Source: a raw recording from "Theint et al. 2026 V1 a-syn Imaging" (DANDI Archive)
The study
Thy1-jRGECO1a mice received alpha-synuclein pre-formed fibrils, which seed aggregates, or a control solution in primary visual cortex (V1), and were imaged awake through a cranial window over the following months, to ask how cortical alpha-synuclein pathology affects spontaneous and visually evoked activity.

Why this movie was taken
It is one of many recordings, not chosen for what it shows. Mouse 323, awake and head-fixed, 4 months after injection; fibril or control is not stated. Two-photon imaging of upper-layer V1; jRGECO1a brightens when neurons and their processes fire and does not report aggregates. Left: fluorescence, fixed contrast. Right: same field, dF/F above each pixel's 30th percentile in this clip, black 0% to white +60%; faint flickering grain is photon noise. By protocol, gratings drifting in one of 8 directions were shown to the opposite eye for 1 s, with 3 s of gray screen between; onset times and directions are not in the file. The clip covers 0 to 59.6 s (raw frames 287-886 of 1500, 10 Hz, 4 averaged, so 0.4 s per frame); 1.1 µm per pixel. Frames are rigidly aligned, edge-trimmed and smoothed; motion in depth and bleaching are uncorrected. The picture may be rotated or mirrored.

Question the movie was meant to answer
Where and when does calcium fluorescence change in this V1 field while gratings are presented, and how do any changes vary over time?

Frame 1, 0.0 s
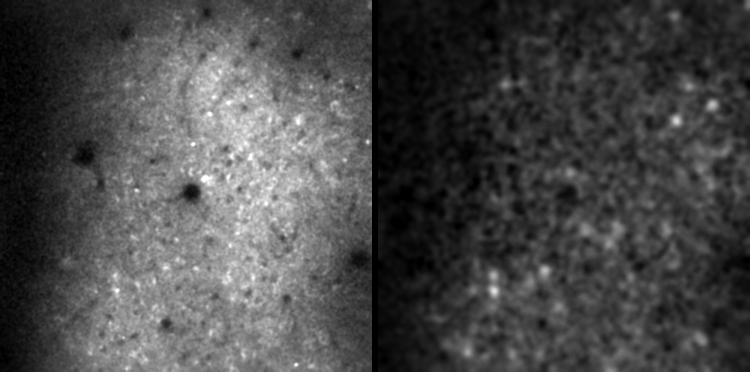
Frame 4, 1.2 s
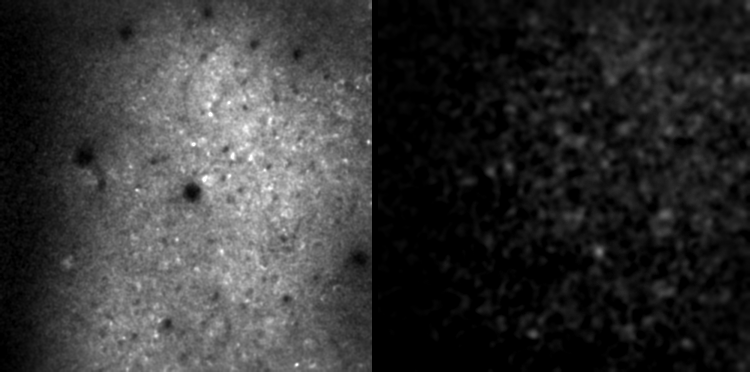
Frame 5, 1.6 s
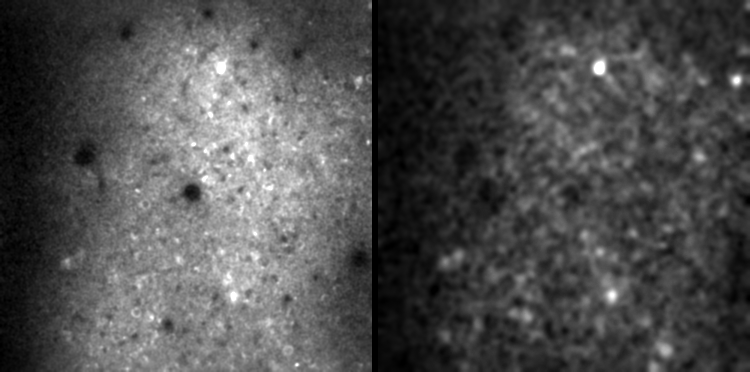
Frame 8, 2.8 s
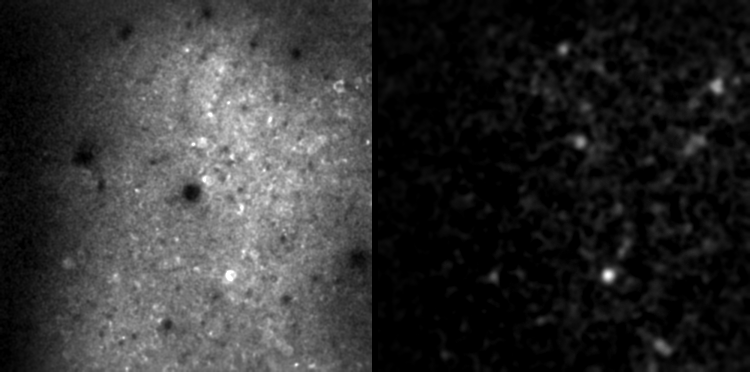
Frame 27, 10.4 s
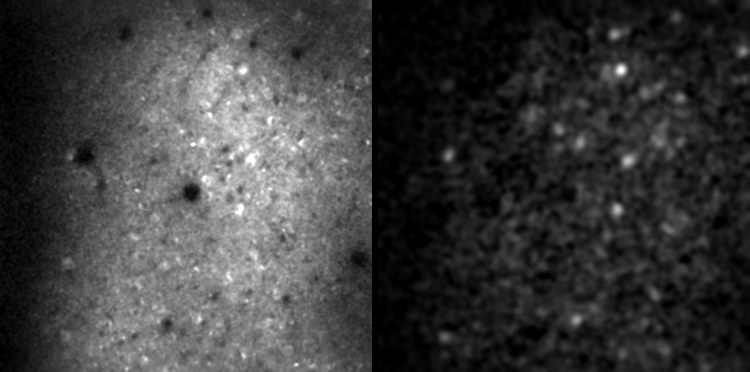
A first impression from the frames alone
Two sets of V1 sites alternate about half a cycle apart at the 4 s grating interval. The notes find more than a hundred sites paced at 4.0 s over fifteen cycles. One set comes on near 1.2-2.8 s of each cycle, the other near 3.2-4.0 s. The frames show different cells at 18.4, 25.2 and 42.4 s than at 28.0, 32.0 and 52.0 s. With a 1 s grating and 3 s of gray, one set may answer the grating and the other its offset, the gray screen or release from suppression. Which set is which is a guess. The balance of the two sets would be a useful circuit measure in a synuclein study.

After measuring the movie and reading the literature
Grating-driven cells alternate with gray-screen cells
In one mouse's visual cortex, about 40 active spots brighten each time the striped pattern is inferred to appear, while a similar number among them tend to dim then and brighten during the gray screen; the strictest uncorrected test confirms the dimming in 15 of 39.

What could not be tested comes first: the file has no stimulus log, so grating onset is inferred, and the gray set failed in the only other mouse with enough paced cells.

In mouse 323, 83 of 300 active sites repeat at exactly 4.0 s, against 1-4 of 300 at eight other periods, and 3 and 1 of 300 in two black-screen movies. After merging near duplicates, 41 sites peak near 3.2-4.0 s of each cycle and 39 near 1.2-2.8 s. Sites classed on half the cycles keep their phase in the other half in 83% of cases. Clear somata are among the top members of both sets. The first reader's two alternating groups are therefore there, with a somewhat smaller count.

Brightness that does not scale with tissue brightness, as stray monitor light would behave, is locked to the cycle in four of four grating movies and neither black-screen movie, and in mouse 598 lasts about one second and leads the tissue signal. In the main movie it is raised at about 2.8-4.0 s, as the first set switches on. That set is thus inferred to be grating-driven.

The second set looks less like an offset burst. It rises about one second after the inferred grating end, stays up through the gray, and its late part peaks just before the next grating. In raw held-out cycles it dims during the grating in 18 of 22 and 15 of 17 sites, while the surrounding ring does not. Its fall at inferred onset appears in 13 of 15 held-out cycles. Suppression by the grating, or preference for gray, is the best reading; some members may be offset cells. The mechanism is untested.

Several results limit this. Only 15 of 39 pass a strict per-cell raw test, though random tissue gives just 2 of 300. Subtracting the surround makes some antiphase sites by itself: 12 of 300 at random positions. Raw pacing alone is common in random tissue, 148 of 300, so it is no support. Event counts by bin are uneven even in one black-screen movie. In mouse 967 the second set does not dim in raw signal, 4 of 22 and 1 of 6, so it is probably made by subtraction there. Mice 598 and 122 have too few paced sites.

Suppressed-by-contrast and offset cells are established kinds in visual cortex (established knowledge). The nearest paper opened, PMC4537103, reports early and late spiking around a brief grating flash. What is new is one mouse's count. The source preprint could not be read and the injection group is unknown, so nothing here bears on synuclein.

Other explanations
1. Transient offset (OFF) response: 0.15 as main account. Seen against: B first rises about 1 s after the inferred grating end and stays up to the next one; the late group (29 site-folds) peaks just before it. The early group (21 site-folds, peak bins 2-4) may include OFF cells. Grating duration was not varied: untested.
2. Subtraction makes silent cells look antiphase: 0.15 for main B as a whole; the best account for mouse 967 B (raw dimming 4/22, 1/6). For: 12/300 random sites in B phase; 24/39 main B not individually secure. Against in main: raw dimming in 18/22 and 15/17 held-out sites; 15/39 strict versus 2/300 random.
3. Vessel shadowing or motion: <0.05. Shadowing is a documented cause of negative responses (PMC7092962). Against: at B sites the ring does not dim over the grating (+0.2 to +1.3%) although it falls 1-1.8% in the first bin versus 7-8% at the site; shift and focus p = 0.06-0.39.
4. Anticipatory ramp: 0.05-0.08; untestable, as the interval never varied.
5. Chance: excluded by wrong-period, spontaneous and held-out tests.

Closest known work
Nearest opened: PMC4537103 (passages). Same: awake mouse V1 cells show two response times around a grating, early (<0.3 s) and late (>0.4 s). Differs: 0.05 s flash, and the late spiking is rebound after it, not activity filling a gray interval that stops at grating onset.
PMC7092962 (opened, passages): two-photon V1 neurons can dim to gratings, attributed to vessel shadowing and corrected. Differs: treated as artefact.
PMC7237886 (opened, passages): gratings with isoluminant gray; no gray-active group in the passages found.
PMC6971207 (opened, passages): reduced response to familiar gratings over days, not within-trial alternation.
PMC13585280 (opened, one passage): nothing relevant found.
PMC6181368 (not opened; abstract): Thy1-jRGECO1a lines. PMC8643497 (not opened; abstract): another synuclein-seeding study.
Left as new: only the count in one mouse. Suppressed-by-contrast and OFF cells in mouse V1 are established knowledge (memory; the search aimed at them was refused).

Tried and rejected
Chance alternation: rejected. Motion or focus lock: no clear lock, x-shift borderline p=0.06. Saturation: negligible. Spatial clustering of the sets: none. Raw pacing as proof of site specificity: rejected, 148/300 random positions show it. A general gray set across mice: rejected for 967. Whether B sites are the spontaneously active ones: 5-month black-screen movie is the same field shifted about 26 px, but only 32 sites matched at patch correlation 0.31 and A and B did not differ (p=0.23, 0.57); inconclusive. 4-month spontaneous movie appears to be a different field.
Could processing have made it? Four-frame averaging makes a cycle exactly 10 frames, but spontaneous movies made the same way lack pacing (3/300 and 1/300). Surround subtraction does create some antiphase sites (12/300 random, and probably most of 967's). The main result used the left fluorescence panel, not the dF/F display. The 60 s clip is 600 of 1500 raw frames; the rest was not seen.

